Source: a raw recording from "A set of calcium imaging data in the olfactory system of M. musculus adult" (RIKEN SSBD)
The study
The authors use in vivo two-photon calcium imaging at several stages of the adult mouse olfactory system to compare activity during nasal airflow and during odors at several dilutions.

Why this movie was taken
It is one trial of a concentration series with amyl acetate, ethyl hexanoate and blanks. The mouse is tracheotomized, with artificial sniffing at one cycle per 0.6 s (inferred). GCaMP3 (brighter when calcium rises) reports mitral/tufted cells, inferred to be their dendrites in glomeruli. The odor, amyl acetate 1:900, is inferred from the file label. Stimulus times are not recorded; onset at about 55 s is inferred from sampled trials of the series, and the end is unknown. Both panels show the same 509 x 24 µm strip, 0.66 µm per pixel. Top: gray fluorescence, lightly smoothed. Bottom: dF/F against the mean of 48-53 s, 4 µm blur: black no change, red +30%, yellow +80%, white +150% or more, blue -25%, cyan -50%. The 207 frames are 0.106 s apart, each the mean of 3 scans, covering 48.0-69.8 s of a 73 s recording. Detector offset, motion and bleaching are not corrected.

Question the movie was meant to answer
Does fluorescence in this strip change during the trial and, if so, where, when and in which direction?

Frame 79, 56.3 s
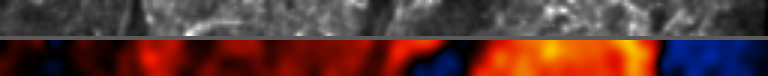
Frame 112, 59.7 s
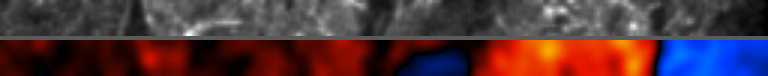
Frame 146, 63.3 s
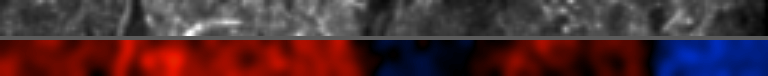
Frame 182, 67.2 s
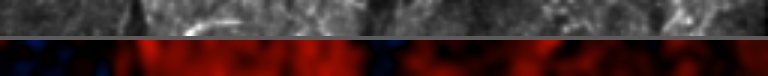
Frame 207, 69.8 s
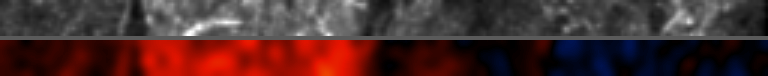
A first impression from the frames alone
Second, long-lasting rise after the probable odor end outlives and matches or exceeds the onset response. Seen: this patch rises at onset (25-30%), sinks to baseline by 61.7 s while the strong patch is still active, then rises again from about 62.0 s. It stays raised inside the same borders to 69.8 s, and late sniffs (67.3-69.2 s) look at least as high as the onset response. Known: some mitral/tufted cells signal falls in concentration (PMC6397952), and GCaMP3 clears in well under a second, so 7-8 s of sniff-modulated elevation needs continuing drive. Inference: this could be release from odor-evoked inhibition, an odor preferring the low residual concentration, or enhanced airflow-driven input. The notes report the same rise at 1:100 while the strong patch stays active, so it does not depend on that patch going silent.

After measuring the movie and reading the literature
One odor patch brightens again after odor ends
In one mouse's smell center, one patch of nerve-cell branches that already pulses with each puff of air brightened when amyl acetate arrived, partly faded, and brightened again about 7 s later, probably as the odor left, in both amyl acetate trials opened (one per dilution) and not in the one odorless trial; the cause is untested.

What cannot be tested comes first. There is no valve, odor or breathing record, no varied odor duration, one mouse and one trial per condition, and the source paper could not be read. Cause and mechanism are therefore inference.

What is seen: the patch around the curved process, about 135 um wide and probably one large glomerulus (inferred), pulses at the sniff rate of 1.67 Hz before odor. Single frames catch different sniff phases, and the first reader's 'baseline by 61.7 s' is a sniff trough. Averaged over sniffs, the amyl acetate 1:900 response is +30%, declines to +17% at 61.5 s, then climbs with half-rise at 62.2 s to +35% and is still +31% at 67-69.7 s. Amyl acetate 1:100 repeats the shape: +20%, about +5% at the minimum, +21%, then +15%. So 2 of 2 amyl acetate trials show the second rise; 1 of 2 exceeds the onset mean. The blank, 0 of 1, does not.

Could processing make it? The step at 62.25 s is 15.8 and 11.1 points; the largest of 239 overlapping null windows is 5.3. It is in 7 of 7 columns of the patch in both trials, in both halves of the rows and at all sniff phases, and survives other averaging periods and assumed detector offsets. dF/F against 48-53 s and scan averaging do not create it. Small focus drift is not excluded, since shifts reach 0.6 px and the increase is uniform in percent; but it is confined to the patch.

What drives it? The strong patch decays about 4 s later at 1:100 than at 1:900, yet the second rise moves by 0.13 s, so it does not await that patch's silence. It comes close to recovery of the suppressed right-hand region (0.1 and 0.4 s apart). Release from inhibition at odor end is the leading account (about 40%). Against it, inhibition of this patch is not seen during amyl acetate, and release alone would not hold it above baseline. Adaptation recovery or residual odor is nearly as likely (35%).

Ethyl hexanoate speaks against a general offset rise: in 2 of 2 trials the patch falls below baseline (to -36% and -27%) and rises only later, later at the higher concentration, as residual odor would predict.

Nearest opened paper: PMC13066794, seconds-long OFF activity in mouse M/T glomeruli. Left as new is a patch raised at both onset and end, with a larger air-locked swing, at two dilutions. PMC6397952, cited by the first reader, mostly reports decreased firing to falling concentration. This is a new case of a known kind.

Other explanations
1. Recovery of sensory neurons from adaptation, or preference for low residual odor (about 35%). For: response declines during presumably constant odor (+30 to +19%); Aa900 exceeds Aa100 in both phases; Aa100's strong patch clears slowly; after ethyl hexanoate the dip and return come 1-2.5 s later at 1:300 than at 1:900. Against: amyl acetate second rise at 62.2 vs 62.4 s despite ninefold dilution; nearly flat for 7 s in Aa900 while the strong patch returns to zero. Test needed: odor trace, sensory-terminal or glutamate imaging; not possible here.
2. Greater gain of airflow-driven input, including central feedback (about 15%). For: swing rises about 1.5-fold (Aa900), 1.2-1.3-fold (Aa100). Against: right region returns only to its baseline swing, so any gain change is local.
3. Optical artefact: focus, motion, hemodynamics, bleaching (about 6%). For: percent increase is uniform over brightness (33-36% in Aa900, 17-19% in Aa100), as a brightness scaling would give; shifts of 0.25-0.6 px exist. Against: stops at patch borders, same time in 2 of 2 amyl acetate trials, absent in blank, opposite sign after the other odor.
4. Slow GCaMP3 clearance of the onset response (<2%). Against: signal falls, then rises; single sniffs are resolved.
5. Apparatus event at a fixed time, e.g. flow change near 62 s (about 2% alone). For: equal timing in both trials cannot separate it from odor end. Against: blank shows no step, but it is unknown whether the blank switched the same valves; right-region swing returns to baseline only.

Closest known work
Nearest: PMC13066794 (opened): two-photon GCaMP6f of mouse M/T dendrites in glomeruli, 5 s odors; OFF responses lasting seconds or longer, anticorrelated with ON; authors suggest release of odor-evoked inhibition. Same: compartment, post-odor rise, seconds-long duration. Left as new: the same patch is raised at both onset and end (they report nearly exclusive ON and OFF sets); equal start over a ninefold dilution (they state that concentration scaling is untested); a larger air-locked swing (no sniff or airflow passage matched).
Patterson, Lagier and Carleton 2013 PNAS (not opened; cited in PMC13066794): odor afterimage in the bulb; could already contain ON-plus-OFF cases.
PMC3578271 (opened): OFF calcium responses in juxtaglomerular neurons, shown by varying duration, isoamyl acetate; other cell class, transient.
PMC6397952 (opened), cited by the first reader: 46 of 49 concentration-change responses raised firing with increments and lowered it with decrements, so it mostly does not support a rise on odor fall.
PMC8059884 (opened): glutamate input to M/T cells can be suppressed, facilitating or outlast odor; M/T suppression nearly always came with reduced glutamate, which favors an input-level account.
PMC3027679 (opened): airflow without odor entrains bulbar activity in rats.
PMC5719977, PMC6597857, PMC7073388, PMC5890244, PMC11908152 (opened): no matching post-odor result found by keyword.

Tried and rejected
Return to baseline at 61.7 s: rejected, a sniff trough. Dependence on silence of the strong patch: rejected. Effect of sniff averaging, sampling phase, a chosen subregion or window: rejected by the null and split tests. Unknown detector offset: subtracting 0.05 or 0.08 raises all values but keeps the order mid < onset < late1 in Aa900. Duplicate frames, saturation, color-map error: no support. Additive haze: not supported. Unresponsive bright process: suggested by coarse columns in a check, not borne out by a check. One washout clock for all events: fits the ethyl hexanoate sequence, fails for the amyl acetate second rise. Last literature query was refused, so airflow-gain precedents are incompletely searched.

